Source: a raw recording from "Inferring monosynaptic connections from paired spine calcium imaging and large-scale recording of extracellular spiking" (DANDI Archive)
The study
The authors grow cortical neurons from embryonic Wistar rats on high-density microelectrode arrays (26,400 electrodes, about 1,000 recorded at once). They image calcium in dendrites and spines while recording spikes across the network, and ask whether the neuron driving a given spine can be identified by matching the spine's calcium signal to the spike trains.

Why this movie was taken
It is one of many paired recordings collected for that matching, not chosen for what it shows. Culture 3445 is filmed with no recorded stimulus or drug; 99 sorted units were recorded simultaneously, not necessarily from the cells in view. One grey panel shows the whole field in a single spinning-disk confocal plane. The calcium indicator is not named; brighter means higher calcium in cell bodies, dendrites and spines. Any faint regular background grid is the chip's electrodes. Imaging ran at 9.8 frames/s; 3 raw frames are averaged per movie frame, about 0.31 s apart, for 0 to 54.92 s (180 frames, an excerpt of 1,800 raw frames). Pixels are binned 2x2, so fast events and fine spines are blurred. Contrast is fixed, gamma 0.6; motion and bleaching are not corrected. Scale is not recorded.

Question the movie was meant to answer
Does calcium change in the cell bodies and dendrites during spontaneous activity, where and when, and do different parts of the field change together or separately?

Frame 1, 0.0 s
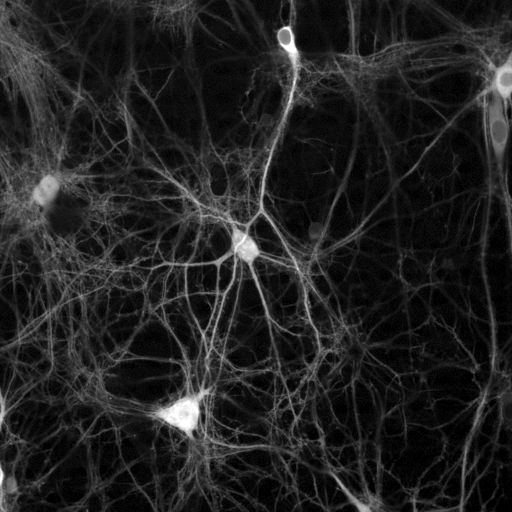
Cortical neurons from embryonic rat have rewired themselves in culture into a dense network, and what this movie can follow is calcium in their cell bodies and dendrites. A central multipolar neuron radiates branching dendrites, a large triangular neuron lies below it, and a small neuron above sends a thick, probably dendritic process down towards the central cell. Finer dendrites and axons, mostly of unidentifiable origin, mesh between them.

In such neurons, action potentials open voltage-gated calcium channels, and calcium rises in soma and dendrites within milliseconds, then is pumped and buffered away over hundreds of milliseconds or longer. Synaptic input can instead raise calcium locally, through NMDA receptors in single spines. Cultures like this often fire spontaneous network bursts, so the test is whether cells and branches rise together or separately.

One frame cannot show whether any cell is active. The triangular soma is brightest, but indicator load and focus could explain that as well as calcium. The upper neuron and two at the right edge have nuclei dimmer than their cytoplasm, as expected of a largely nucleus-excluded indicator, whereas the central and triangular somata look more filled. Their smooth, continuous dendrites suggest healthy cells; this frame is the reference for later changes.

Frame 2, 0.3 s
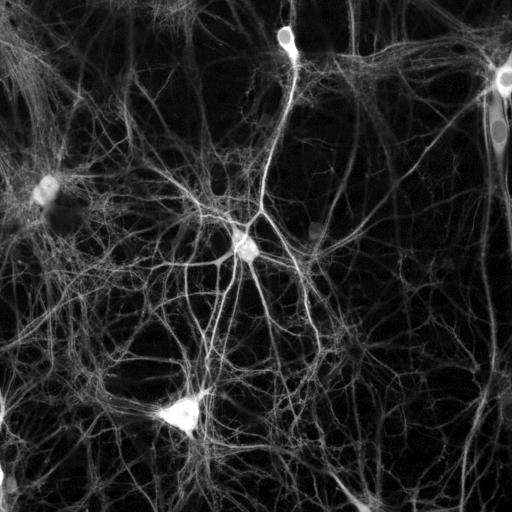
Most of the network has probably just fired together. Within one 0.3 s step calcium rises in every large cell in view: by about 40% in the right-edge neuron's cytoplasm and its long, probably dendritic process, by half in the spindle-shaped cell below it, by nearly half in the dendrites converging on the triangular neuron, and by 28% along the upper neuron's thick process. The central neuron joins too, its leftward and stout downward dendrites gaining about 20 to 30% and its soma 13%.

A small dim round cell beside the upper process stays level, so lamp flicker or a focus shift explains the rise poorly. The electrode array also recorded one of its highest network firing peaks at the start of the clip (60 spikes per 0.25 s, against a median of 4), which points to a synchronous burst carried by recurrent excitation.

Action potentials opening voltage-gated channels would raise soma and dendrites together like this. At 0.3 s per frame neither spike number nor which cell led can be read, and because some cells were already bright in the first frame, the burst may have begun earlier. The triangular and upper somata are now close to the display limit, so their gains are underestimated.

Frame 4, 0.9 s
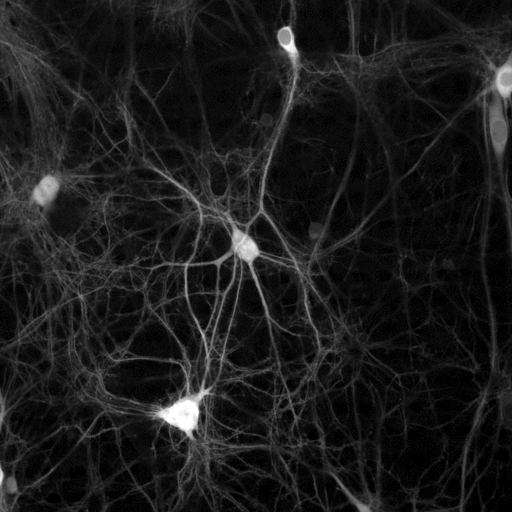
The shared burst is over for most of the network, and calcium is being cleared. Between 0.3 and 0.9 s it falls by about 60% in the upper neuron's thick process and the right-edge neuron's long process, and by about 40% in the right-edge and spindle cells' cytoplasm. The central neuron clears with them: its leftward and stout downward dendrites lose over a third of their signal and its bright soma about 15%. A dim round cell holds steady, which argues against bleaching or defocus. Pumps and sodium–calcium exchange are probably removing the calcium; thin processes usually clear fastest because they have more membrane per volume.

The triangular neuron departs from this. Its converging dendrites fall at 0.6 s, then rise again by about 20% at 0.9 s while everything around them fades. A rise shared by several of its branches fits more spikes fired by this cell after the burst had ended elsewhere; its near-saturated soma cannot show it.

A process crossing over the central soma fades along with the upper neuron's branch and so probably belongs to that cell. The first frame was probably not a resting baseline, since all these cells now fall below it or close to it.

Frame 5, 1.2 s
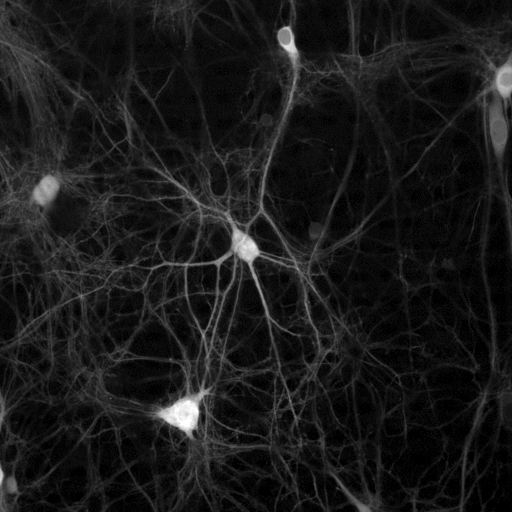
The central neuron has probably just fired on its own schedule, though weakly. Calcium rises together by about 5 to 15% along several of its dendrites, including the thick leftward branch, its long continuation and the stout downward dendrite, with no measurable rise in the soma. A rise shared by opposite branches in one step fits action potentials back-propagating into the tree and opening voltage-gated channels, better than input to one branch or a few spines. Broad synaptic drive could contribute.

The triangular neuron does the opposite. After its own second rise at 0.9 s, calcium falls by about 40% in the processes converging on it, including a long one that climbs past the central cell toward the upper left. That process fades along its length where it crosses the brightening leftward dendrite, so it probably belongs to the triangular neuron. Focus or bleaching would not produce opposite changes at one crossing.

The upper and right-edge neurons keep clearing and show no new rise, so this is not a second field-wide burst.

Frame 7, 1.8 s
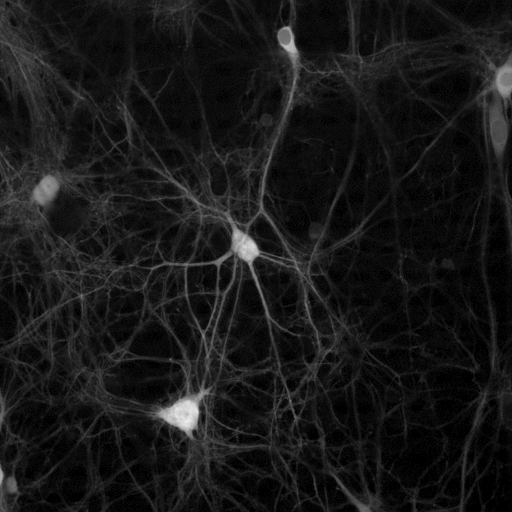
The central neuron is now clearing the calcium it gained at 1.2 s. Its leftward dendrite, the long continuation and the stout downward dendrite dim together by 25 to 30% over the next 0.6 s, while its soma dims by about 12%. A rise followed by a decay shared across opposite branches supports a cell-wide transient, probably driven by back-propagating spikes, and nothing suggests that one branch was driven on its own.

The triangular neuron's soma is now visibly losing calcium too, and small dark spots, possibly nucleoli, stand out where the signal was nearly uniform. Its processes began fading earlier, which fits slower clearance from a large soma with little membrane per volume, although its near-saturated signal could have hidden an earlier fall.

The right-edge neuron, the spindle cell below it and much of the fine mesh also keep fading, whereas a dim round cell beside the upper process stays level, so bleaching is an unlikely cause. No cell shows a clear new rise: the network is probably in a lull, but its resting level is still unknown.

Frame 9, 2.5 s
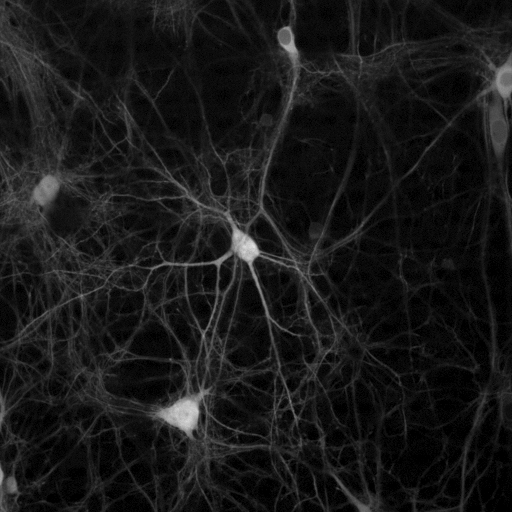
The central neuron has probably fired again, a little over a second after its last transient and just ahead of the rest of the network. By 2.1 s calcium climbs about 25% in its thick leftward dendrite, about 15 to 20% in the stout downward dendrite and 40% in a thinner side branch, and at 2.5 s it is higher still, while the soma gains only about 5%. The same branches rising together again favour back-propagating spikes over input to one branch, though diffuse synaptic drive remains possible. The soma is bright at rest and has less membrane per volume than a thin dendrite, so its fractional rise should be smaller.

At 2.1 s nearly everything else is still clearing: the upper and right-edge neurons fade, and the triangular soma dims further, exposing more internal structure. That contrast argues against a focus shift.

By 2.5 s faint rises follow elsewhere, about 20% in the right-edge neuron's long process and the bottom-edge cell's process and a few percent in the fine mesh. The lull may therefore be ending, with the central neuron either an early participant or answering the same growing synaptic drive.

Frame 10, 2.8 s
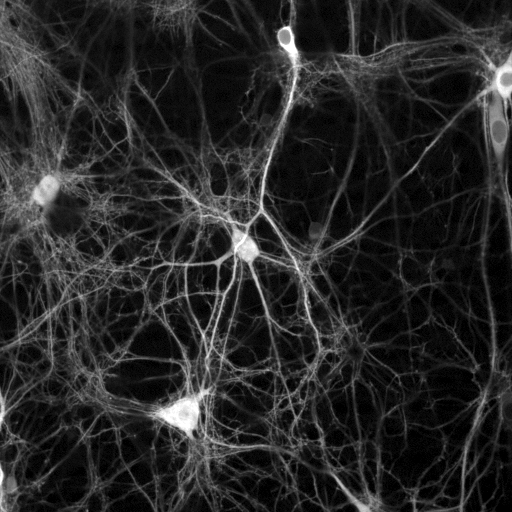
The network has just fired a synchronous burst, roughly 2.5 s after the first shared transient, and the central neuron takes part. Within one 0.3 s step calcium rises nearly fourfold in the upper neuron's branched process, almost threefold in the right-edge neuron's cytoplasm, the spindle cell and the triangular neuron's dendrites, and strongly in the fine mesh. Recurrent excitatory synapses probably recruited these cells, whose spikes then opened calcium channels. The electrode array independently records a network firing peak at 2.7 s (55 spikes per 0.25 s).

The central neuron's leftward dendrite gains about half again, its stout downward dendrite about two thirds, a thin side branch 90%, and its soma a quarter. These gains look modest beside the blaze of the upper neuron's process crossing its soma, because the central cell is already bright at rest. Since its dendrites had been climbing since 2.1 s, it entered the burst early rather than standing outside it.

The dim round cells do not fade and the neurites keep their sharpness and position, so this is calcium entry rather than refocusing.

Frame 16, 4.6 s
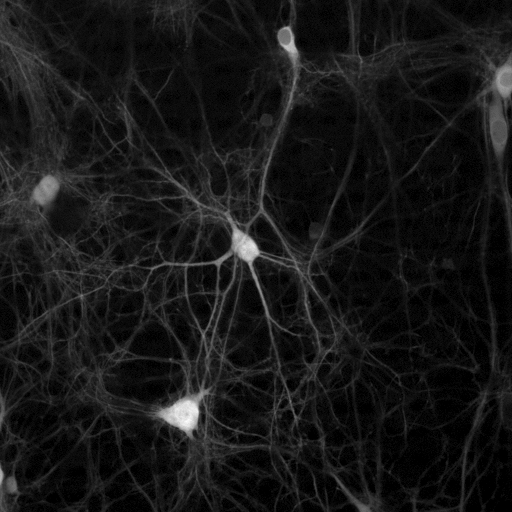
The network is clearing calcium after its burst. The upper neuron's branched process, the right-edge neuron's long process and the fine mesh lose most of their gain by about 3.7 s, then change little to 4.6 s, while the right-edge cytoplasm and the somata go on falling. A fast fall that flattens fits spiking that stopped while pumps and exchangers returned calcium toward rest, so this is the best baseline so far. Nuclear signal in the upper and right-edge neurons peaks a step later than the cytoplasm and falls more slowly, as expected if calcium must diffuse in and out.

The central neuron clears with the others to 3.7 s, then departs from them. At 4.0 s calcium rises again by about 20% in its stout downward dendrite and 10 to 15% in its leftward and side branches, with almost none in the soma, while every neighbour keeps fading; by 4.6 s this too has decayed. The cell probably fired once more after the burst, although the bias toward one dendrite leaves room for local synaptic input.

The triangular neuron's dendrites stay raised until about 4.0 s, so it may have fired longer. A dim round cell beside the upper process brightens by a quarter at 3.1 s and fades slowly, perhaps a weakly loaded neuron or glial cell responding to a large burst.

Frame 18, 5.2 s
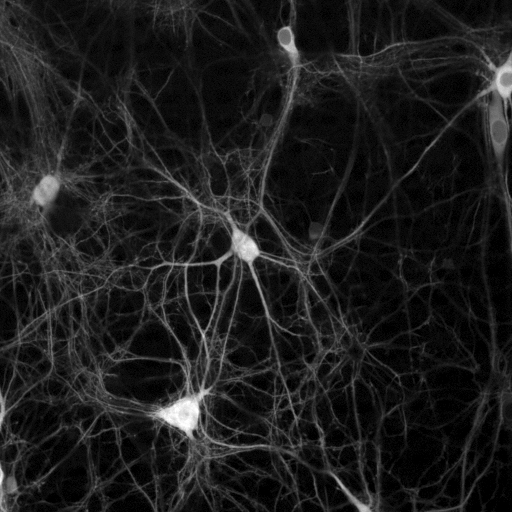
The network has most likely fired a third shared burst, about 2.4 s after the one at 2.8 s, and this one is weaker and more selective. Calcium is near its post-burst low at 4.9 s, then within one 0.3 s step it more than doubles in the triangular neuron's converging dendrites and the bottom-edge cell's process, rises by about 80% in the right-edge neuron, and spreads through neurites across the field. The electrode array shows a smaller firing peak at 4.9 s (32 spikes per 0.25 s, against 55 at 2.7 s). The low state before such a broad rise fits recurrent excitation reigniting the network, perhaps after synapses recovered from depression, but two intervals do not establish a rhythm.

Participation is graded. The upper neuron, so strong at 2.8 s, gains only about 25% in its process. The central neuron is recruited moderately: its leftward, downward and side branches rise by 25 to 40% and its soma by 12%. Two bright branches beneath it lead into the triangular neuron and rise with that cell, whereas the branch between them, which crosses the central soma, stays dim with the upper neuron and probably belongs to it.

The dim round cells stay level, so the rise along whole dendrites is calcium entry during spiking rather than refocusing.

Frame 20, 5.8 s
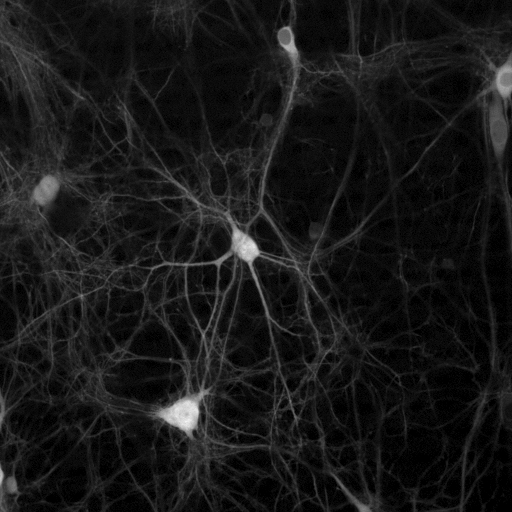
The network's third shared burst has ended, and the cells that joined it are clearing calcium. From 5.2 to 5.8 s the triangular neuron's converging dendrites and the right-edge neuron's long process lose about half their signal, the bottom-edge cell's process about 60%, and the right-edge and spindle cells' cytoplasm about 40%. This fast rise and slower fall fits brief spiking followed by extrusion and uptake, and strengthens the case for a real calcium transient at 5.2 s. A dim round cell stays at nearly the same level, so bleaching or defocus explains the fade poorly.

The central neuron decays with the rest: its leftward and stout downward dendrites and side branches fall by 30 to 40% and its soma by 10%, matching the moderate rise it showed at 5.2 s, so it took part in this burst. Branches beneath it that lead into the triangular neuron fade with that cell, supporting their assignment to it.

The triangular soma dims by only 15%, again consistent with slower somatic clearance, though its near-saturated signal limits that comparison. The upper neuron's thick process falls by a little under a quarter, matching its weak recruitment.

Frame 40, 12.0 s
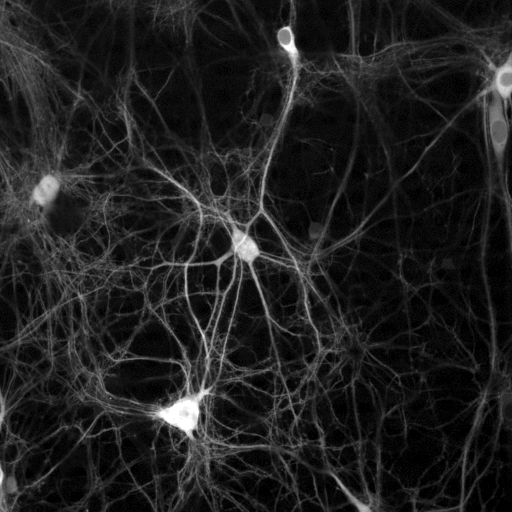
The network has fired three more bursts, and cells have also been active alone between them. At 6.4 to 6.8 s calcium surges in every large cell, the central neuron's dendrites doubling, in a burst nearly as large as the one at 2.8 s. At 9.8 s a weaker one lights the triangular, left, right-edge, spindle and central neurons but hardly the upper one, and decays by about 11 s. At 11.7 s calcium surges again through the upper neuron's branched process and the mesh; the triangular dendrites rise further by 12.0 s while the upper process already fades, so firing was probably staggered or lasted longer in that cell.

Three solo events stand out. The central neuron's dendrites rise again near 7.7 s while its neighbours clear, about a second after the burst, as at 4.0 s. At 11.0 s a thick process down the right margin and fine neurites at the lower right light up by themselves. At 11.4 s the central neuron fires alone: all its major branches gain 20 to 30% and its soma 10%, one step before the whole network follows.

The process crossing the central cell's leftward dendrite follows the triangular neuron throughout, supporting the earlier assignment. The central cell thus joins each burst and may sometimes precede one.

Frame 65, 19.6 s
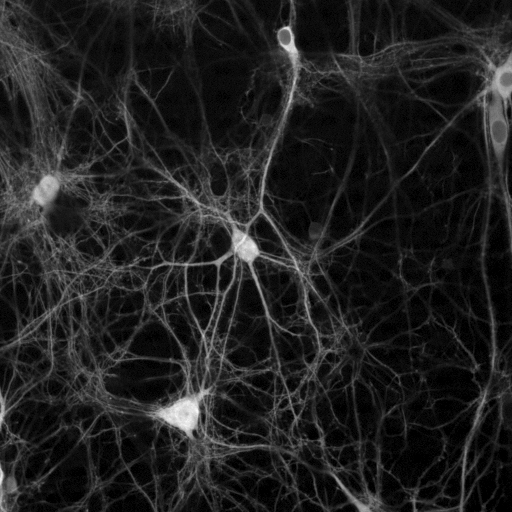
The network has fired four more bursts, near 14, 16, 18.1 and 19.6 s, and they recruit cells to different degrees. Those near 14 and 16 s raise every large neuron, including the upper one. At 18.1 s calcium jumps in the triangular neuron's dendrites, the left neuron, the bottom-edge cell and much of the fine mesh, while the upper neuron gains only about 15%. At 19.6 s the upper neuron's cytoplasm and branched process more than double from a low at 19.3 s, with the right-edge neuron and the mesh.

The triangular neuron joins the last burst too: its dendrites rise by 75 to 90% in that step, though its large soma has gained only a few percent. It also fires by itself at 17.2 s, when its dendrites rise by half while nearly all its neighbours fade. Its own spiking or a private input could drive that.

The central neuron takes part in all four. Its leftward dendrite gains about a third at 18.1 s and 60% at 19.6 s, with smaller rises in the soma. The line across its soma reappears with the upper neuron's rise, supporting its assignment to that cell. Changing starting sites or synapses still depressed by the previous burst could explain why the mix of cells varies.

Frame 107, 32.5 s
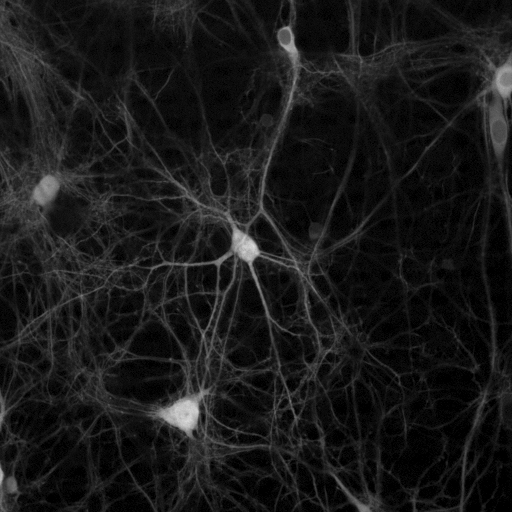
The network has kept bursting about every two seconds, at roughly 21.5, 23.3, 25.2, 27.0, 28.8 and 31.0 s, and has just cleared the last of these. The first five recruit every large neuron. Between 27 and 30 s the triangular neuron's dendrites rise again at 28.2 s on their own and its soma stays near the display limit, so closely spaced firing probably summed there.

The burst at 31.0 s is different. Within one step the fine mesh, the left neuron, the bottom-edge cell and the right-edge neuron rise, the last more than doubling, yet the upper neuron hardly changes. The central neuron joins: its leftward and side branches gain 35 to 55% and its soma 10%. The triangular dendrites peak a step later, at 31.3 s, as at 12.0 s, which probably reflects longer firing or slower calcium accumulation and clearance in that cell. Recruitment thus varies from burst to burst, perhaps through different initiation sites or synaptic depression.

Most of the gain is gone by 32.1 s. At 32.5 s calcium begins to edge up in the upper process and the central neuron's dendrites while the somata of the left and triangular neurons still fall, which could mark the start of new synaptic drive.

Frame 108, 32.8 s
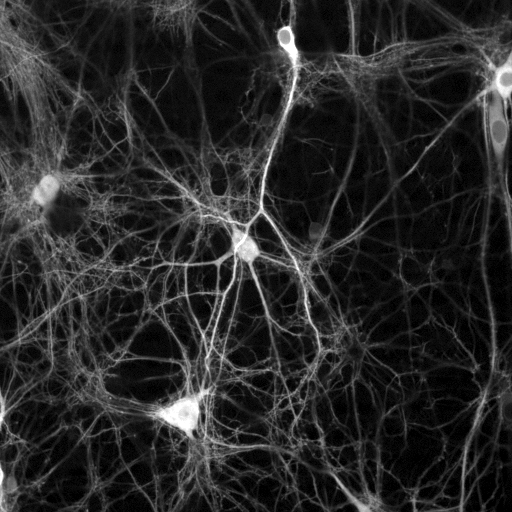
The network has fired again within one 0.3 s step, about 2 s after its last burst, and this is the largest field-wide rise so far, with the upper neuron strongly recruited. Calcium increases more than threefold along its branched process, threefold in the triangular neuron's dendrites and more than twofold in the right-edge neuron, together with the fine mesh. The array's highest firing peak (61 spikes per 0.25 s) falls at 32.6 s. The upper cell gained almost nothing last time, so it may have been less refractory or received stronger recurrent drive. Its branches light up together over their whole length, which favours back-propagating spikes opening calcium channels over local synaptic input.

This filling also traces its arbor: one branch crosses the central soma and continues down between the triangular neuron's ascending dendrites.

The central neuron is fully recruited too. Its leftward dendrite gains about 70%, its stout downward dendrite nearly doubles, a thin side branch more than doubles, and its soma rises by 30%. The same dendrites widen little while their signal climbs, and no dim round cell shows a clear fall, so a focus change is unlikely.

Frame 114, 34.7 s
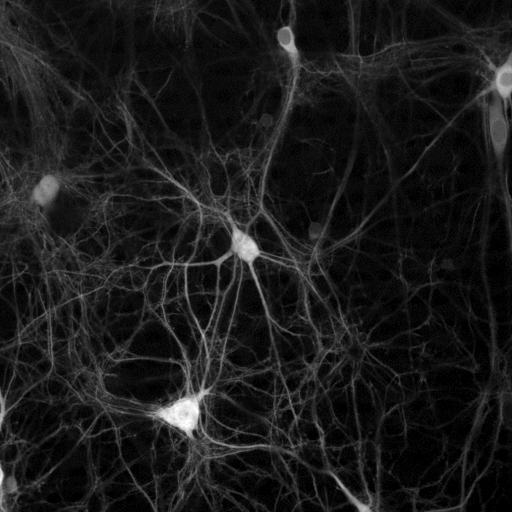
The burst at 32.8 s has cleared, and part of the network is now active again without the upper neuron. Calcium falls steeply over the first 0.9 s in the upper cell's branched process, the right-edge neuron's process and the fine mesh, then flattens by 34.1 to 34.4 s, as expected when firing stops and extrusion returns calcium toward rest. The central neuron's dendrites and soma decay on the same course. The branch across the central soma fades along with the upper cell's process, supporting its assignment to that cell.

Within the last two steps calcium rises in the triangular neuron's converging dendrites, by about half in the last one, and in the bottom-edge cell's process, which more than doubles; nearby neurites and, more weakly, the right-edge neuron follow. The upper neuron, the left neuron and the fiber bundle at the upper left stay low or keep falling, so this is a partial burst or its beginning. The array shows a small firing peak of 22 spikes per 0.25 s at 34.1 s.

The central neuron joins only faintly: its leftward dendrite and thin side branch gain about 10%, its stout downward dendrite and soma almost nothing. Weak synaptic drive could produce that as well as a few spikes.

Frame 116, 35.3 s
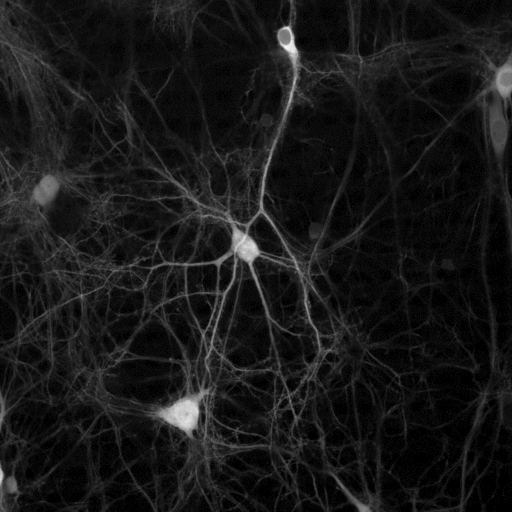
The upper neuron is now firing largely on its own, while the cells active at 34.7 s recover. Calcium climbs over two successive steps in its cytoplasm and whole branched process, which suggests repeated spikes rather than a single one. Over the same 0.6 s, the triangular neuron's soma and converging dendrites, the bottom-edge cell's process and the fine mesh fade. Opposite changes in neighbouring cells, with the small round cells giving no matching change, argue against focus or bleaching.

The 34.7 s event was therefore a partial burst already ending, not the start of a full one. The array shows no network firing peak near 35 s, in keeping with a nearly solitary event. The upper neuron may have been excited late through several synapses, or have fired independently; its delay is far longer than a single synapse needs.

With the surroundings dim, its arbor stands out: the process forks above the central soma, one branch crossing that soma and running down, with a side branch curving left, and the other descending beside it. The central neuron's own leftward and downward dendrites and soma slip back by about 5 to 12%, so it does not follow the upper cell even though that cell's dendrite lies across it.

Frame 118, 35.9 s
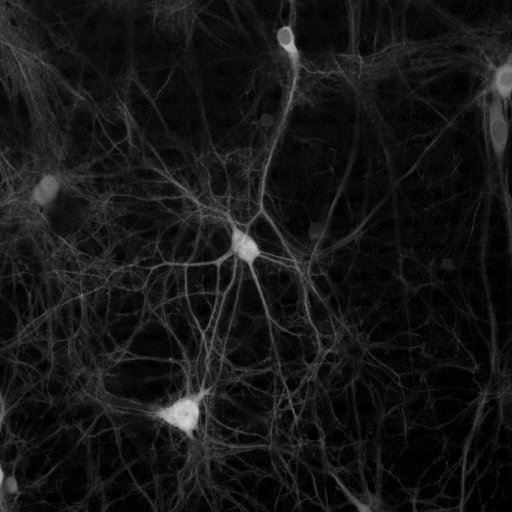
The upper neuron has stopped firing and is clearing its calcium, which completes the largely solitary transient that peaked around 35.3 s. Its cytoplasmic ring, thick process and both branches beyond the fork fade over two successive steps, losing over 40% in 0.6 s. The decay runs along the whole arbor, as expected if back-propagating spikes had loaded every branch and pumps and exchangers are now emptying them together.

The decay also helps trace the cell. The branch across the central soma almost vanishes, and the side branch curving left below that soma fades with it, supporting both assignments. A thin, winding neurite beside the upper process and fine twigs at the end of the outer descending branch dim in parallel, so they probably belong to this cell too.

The central neuron also sinks: its dendrites fall by about 25% and its soma by 15%, to about their lowest level so far, as the network enters a deep lull. The spindle cell at the right edge does the reverse, its cytoplasm rising by about a fifth at 35.6 s while the right-edge neuron above it keeps clearing, so it too can be active without the burst.

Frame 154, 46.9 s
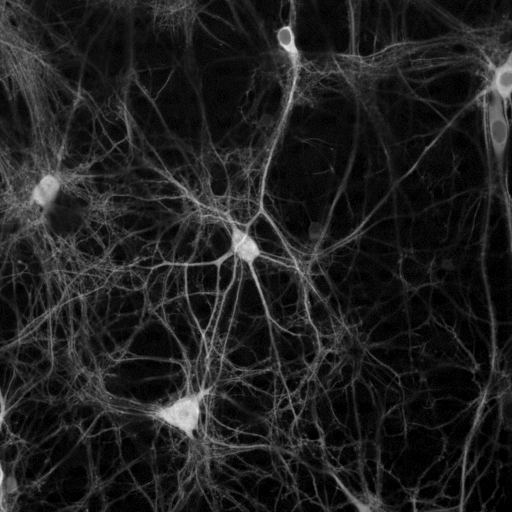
The network has gone on bursting, at about 36.2, 38.5, 40, 42, 45 and 46.9 s, with a pause of about 3 s before the one at 45 s. The first is nearly as strong as that at 32.8 s; the one near 38.5 s is weak and barely recruits the left and upper neurons.

At 45.1 s calcium is high in the triangular neuron and its converging dendrites, the upper, right-edge and left neurons, the central neuron and the fine mesh. The mesh loses most of its gain by 45.7 s, while the triangular dendrites stay bright at 45.4 s and are low by 46.0 s, repeating their slower recovery. The lull at 46.6 s resembles the state at 35.9 s, so little calcium has accumulated and bleaching is slight.

By 46.9 s most cells have risen again within one step. The upper neuron's process and the triangular neuron's dendrites about double; the triangular cell is still below its level at 45.1 s, but it often peaks a step after the mesh. The central neuron joins, its leftward and downward dendrites gaining 40 to 55%, a thin side branch 80% and its soma 20%. The dim round cells do not fade, so the rise across so many cells reflects spiking rather than a focus shift.

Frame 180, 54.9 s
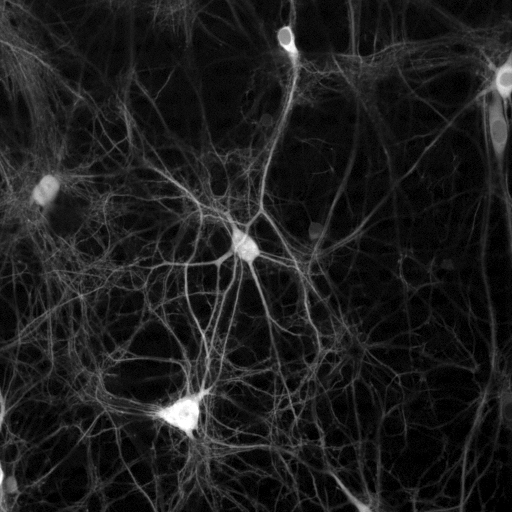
The network has fired five more times, with the burst of 46.9 s peaking at 47.2 s and others near 49, 50.6, 52.4 and 54.3 s, and is clearing the last one as the movie ends. After the 52.4 s burst the triangular neuron's dendrites rise once more at 53.1 s while all its neighbours fade; calcium then falls to a low by 54.0 s. It jumps by 54.3 s, about threefold in the upper neuron's branched process and by 85% or more in the right-edge neuron and the mesh, but by only a quarter to a half in the triangular neuron's dendrites, which had not fully recovered. The right-edge cytoplasm climbs further to 54.6 s; by 54.9 s its long process and the upper process have faded more than its cytoplasm, again suggesting slower somatic clearance.

The triangular soma stays close to the display limit from about 52.4 s to the end, so closely spaced transients have probably summed there. Its long process past the central cell brightens with it, supporting that assignment. The central neuron takes part: its dendrites gain 60 to 120% at 54.3 s, and its soma is up by a third at 54.6 s.

Over this movie, soma and dendrites of one cell mostly change together, whereas cells share bursts unevenly and sometimes act separately.

